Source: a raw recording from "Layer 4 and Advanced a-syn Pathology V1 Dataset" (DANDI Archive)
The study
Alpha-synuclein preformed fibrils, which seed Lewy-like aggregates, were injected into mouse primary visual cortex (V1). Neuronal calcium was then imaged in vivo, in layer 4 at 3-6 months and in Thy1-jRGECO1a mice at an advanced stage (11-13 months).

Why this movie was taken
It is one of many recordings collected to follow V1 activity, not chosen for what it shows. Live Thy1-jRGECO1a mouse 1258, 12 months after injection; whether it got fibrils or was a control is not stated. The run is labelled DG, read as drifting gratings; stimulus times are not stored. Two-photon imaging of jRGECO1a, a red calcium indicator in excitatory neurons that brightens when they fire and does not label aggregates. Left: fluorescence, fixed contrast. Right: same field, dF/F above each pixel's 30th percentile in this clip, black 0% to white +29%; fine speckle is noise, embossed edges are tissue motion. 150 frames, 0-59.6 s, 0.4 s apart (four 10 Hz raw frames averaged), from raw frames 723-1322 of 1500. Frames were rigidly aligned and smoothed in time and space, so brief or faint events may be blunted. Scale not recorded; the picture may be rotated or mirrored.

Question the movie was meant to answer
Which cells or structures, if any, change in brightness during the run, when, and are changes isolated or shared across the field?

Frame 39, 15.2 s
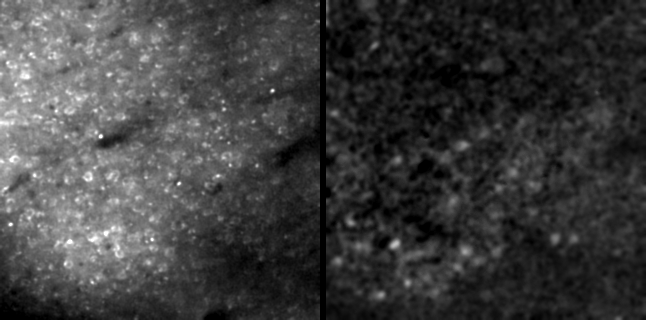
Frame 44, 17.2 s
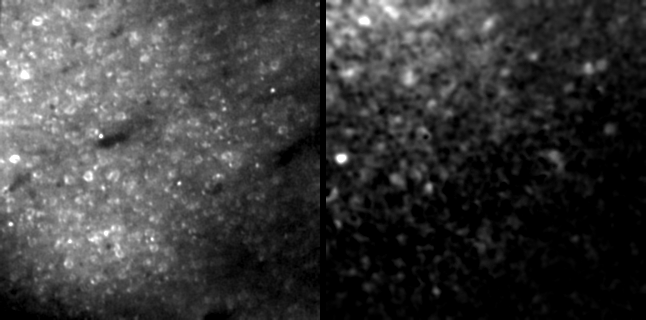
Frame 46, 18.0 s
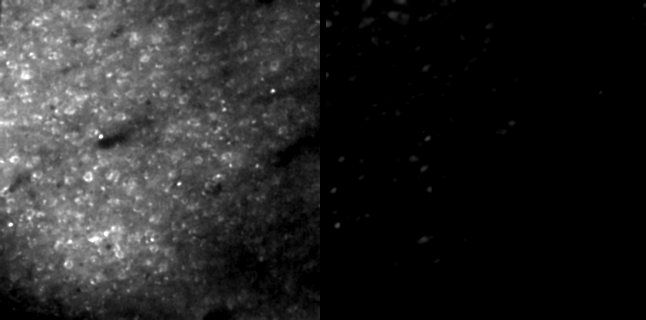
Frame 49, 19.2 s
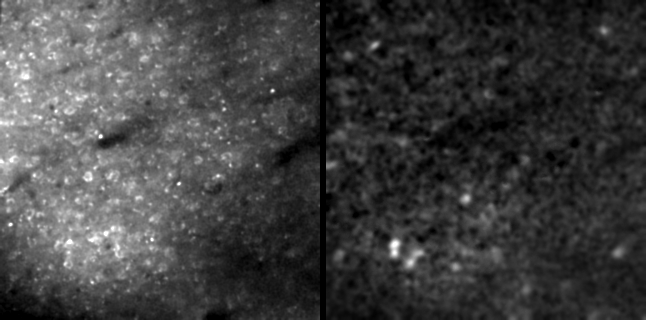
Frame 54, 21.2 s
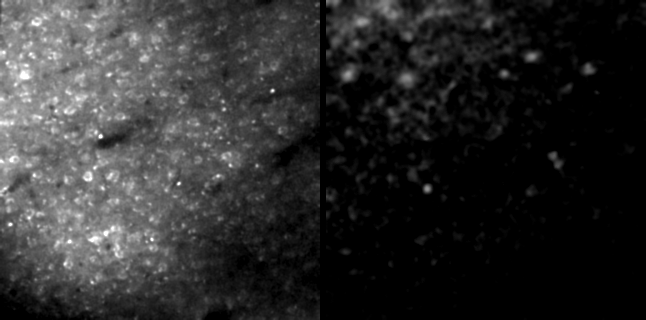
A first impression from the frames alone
The same small set of somata brightens at the bottom of separate field-wide falls. The notes report brightening at 42.4 and 57.6 s as separate brief firing, but the same three positions are lit both times while nearly all other tissue is below baseline. The upper-field member also stands out at 13.6 s, and weakly at 18.4 and 22.0 s, again in troughs. A repeated positive signal against a global loss suggests a specific set of cells. They could be neurons excited by the movement or state that accompanies the fall, or cells entering the focal plane as the tissue shifts. The recurrence is seen; the cause is not.

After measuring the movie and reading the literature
One cell rebounds after repeated field-wide dimming
In a mouse visual cortex recording that dims briefly ten times, one cell out of 325 bright spots brightens just after nine of the ten dimmings and after the one main dimming of a second run, but slow tissue movement is not ruled out, and the two other cells noticed join in clearly only twice, which chance can explain.

What cannot be tested comes first: there is no z-stack, stimulus record or behaviour, and the frames are too slow and smoothed to show this indicator's decay. The cause of what follows is inferred.

The first reader saw three cells lit at the bottom of two field-wide falls and asked whether they form a set. The cells are there, but not as one set. The whole field dims ten times by 7 to 11% and recovers in about a second, near a four-second grid and after a burst of cell activity. Fine structure survives almost intact.

Cells B (by the vessel) and C (left) brighten clearly at 2 of 10 falls, as compact somata. Two active cells shared by two falls is what shuffled events give, and neither answers the spontaneous fall. Sparse firing is enough.

Cell A (upper field) is weak at 42 s, contrary to the note, yet a rise follows 9 of 10 falls, and 9 of its 10 peaks follow a fall. No circular shift does as well. In the spontaneous run of the same plane, a separate test, it is first of 327 spots at the one main fall.

Could tissue movement do this? At equal field level A is brighter on recovery in 9 of 10 falls, the strongest such effect of 325 spots, while its 12 neighbours stay quiet. That excludes an instantaneous displacement. It does not exclude a delayed one: lagged field and shift predict A in held-out halves (r = 0.60, fifth of 325), 19 spots show the same sign in nine or more falls, and a fixed fall-locked pattern recurs between runs without A. Only 4 of 10 rises pass twice A's own noise, and in the spontaneous run 5 of 7 of its peaks come outside the fall.

Processing: I measured the left panel, so the right panel's 30th-percentile baseline did not create A. The averaging and 1-2-1 smoothing are symmetric and cannot create a lag, though they blur events. Background subtraction inflates small rises. Raw frames 723-1322 of 1500 were shown; falls outside are unseen.

Delayed reactivation after gratings is known in mouse V1 (PMC4537103), as are vascular falls. What is left is one cell in one mouse, with one spontaneous fall. Injection status is unknown, so nothing here bears on synuclein. Raw 10 Hz runs with stimulus times, behaviour and a z-stack would decide it.

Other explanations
1. TISSUE MOVEMENT THROUGH FOCUS (about 22% for A if delayed or elastic, 8% for B and C). For: lateral shifts of about 0.2 px accompany falls, dx correlates 0.47 with the field; a recurring map; lagged prediction of A; B and C amplitudes follow shift size (r 0.43-0.71, driven by two falls). Against: correlation to the reference is the same in and out of falls (0.966, 0.967); B and C are near zero at the -10.3% fall of 46.0 s; hysteresis of A and quiet neighbours. Not excluded.
2. BACKGROUND SUBTRACTION OR DISPLAY (about 8% for A's small rises, under 3% for large events). For: a falling annulus inflates a ratio, and a dark vessel edge gives a false +14-18% this way. Against: raw light also rises at the large events and around 9 of 10 falls for A.
3. VASCULAR OCCLUSION (about 30% as part of the fall, under 5% for the cells). For: grating onset lowers GFP signal in V1 (PMC12119086). Against: recovery within about 1.2 s and kept contrast.
4. STRAY STIMULUS LIGHT (about 5% for the fall). Loss runs from -35 units in dark pixels to -83 in bright ones.
5. A COORDINATED A-B-C ENSEMBLE (about 8%). For: in-run correlations 0.39-0.67. Against: -0.02 to 0.13 in the spontaneous run and chance overlap.

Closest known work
NEAREST OPENED: PMC4537103 (passages). V1 neurons in awake mice give an early response and a delayed reactivation hundreds of milliseconds after a grating flash. Same: late firing after an evoked burst in V1. Differs: their late-active cells are preferentially those activated early, whereas A is marked by rising as a field-wide fall recovers, once also in a spontaneous run. Left as new: one cell with that coupling, cause untested.
PMC12119086 (passages): grating onset lowers apparent GFP fluorescence in V1 by occlusion, with single cells varying. Same: fall tied to gratings. Differs: activity-independent label, no single rebounding cell described in the passages read.
PMC12043506 (passages): S1 neurons differing in coupling to spontaneous movement. Differs: S1, measured behaviour.
PMC6181368 (passages): Thy1-jRGECO1a half-decay with gratings. Indicator only.
PMC8643497 (passages): fibril-seeded S1, raised whisking-associated activity and correlation. Differs: area, seeding site, no opposing cell in the passages read.
PMC13171287 (not opened, abstract only): soloists and choristers in macaque V1 and V4.

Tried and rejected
Three cells as one fall-locked set: rejected, 2 of 10 falls, chance overlap, no correlation in the spontaneous run. Post-fall maps at 42 and 57 s as specially alike: r = 0.05, highest pair but negligible. Bright vessel edge as real brightening: rejected, its raw light falls 5-7% and its surround falls more. Many fall-locked cells: 12 spots at p <= 0.014 against 4.6 expected, 2 of them 4% or more; the other grating movies give 8, 9 and 14, none of 4%. The second spot (77,16) is only 13th in the spontaneous run. The event detector finds both events of B and C and A's 14.0 s event, but misses A's small ones and shows no excess at trough to +0.4 s. DG07 is another plane, so A cannot be sought there. Lagged movement regression was run and does not clear A.

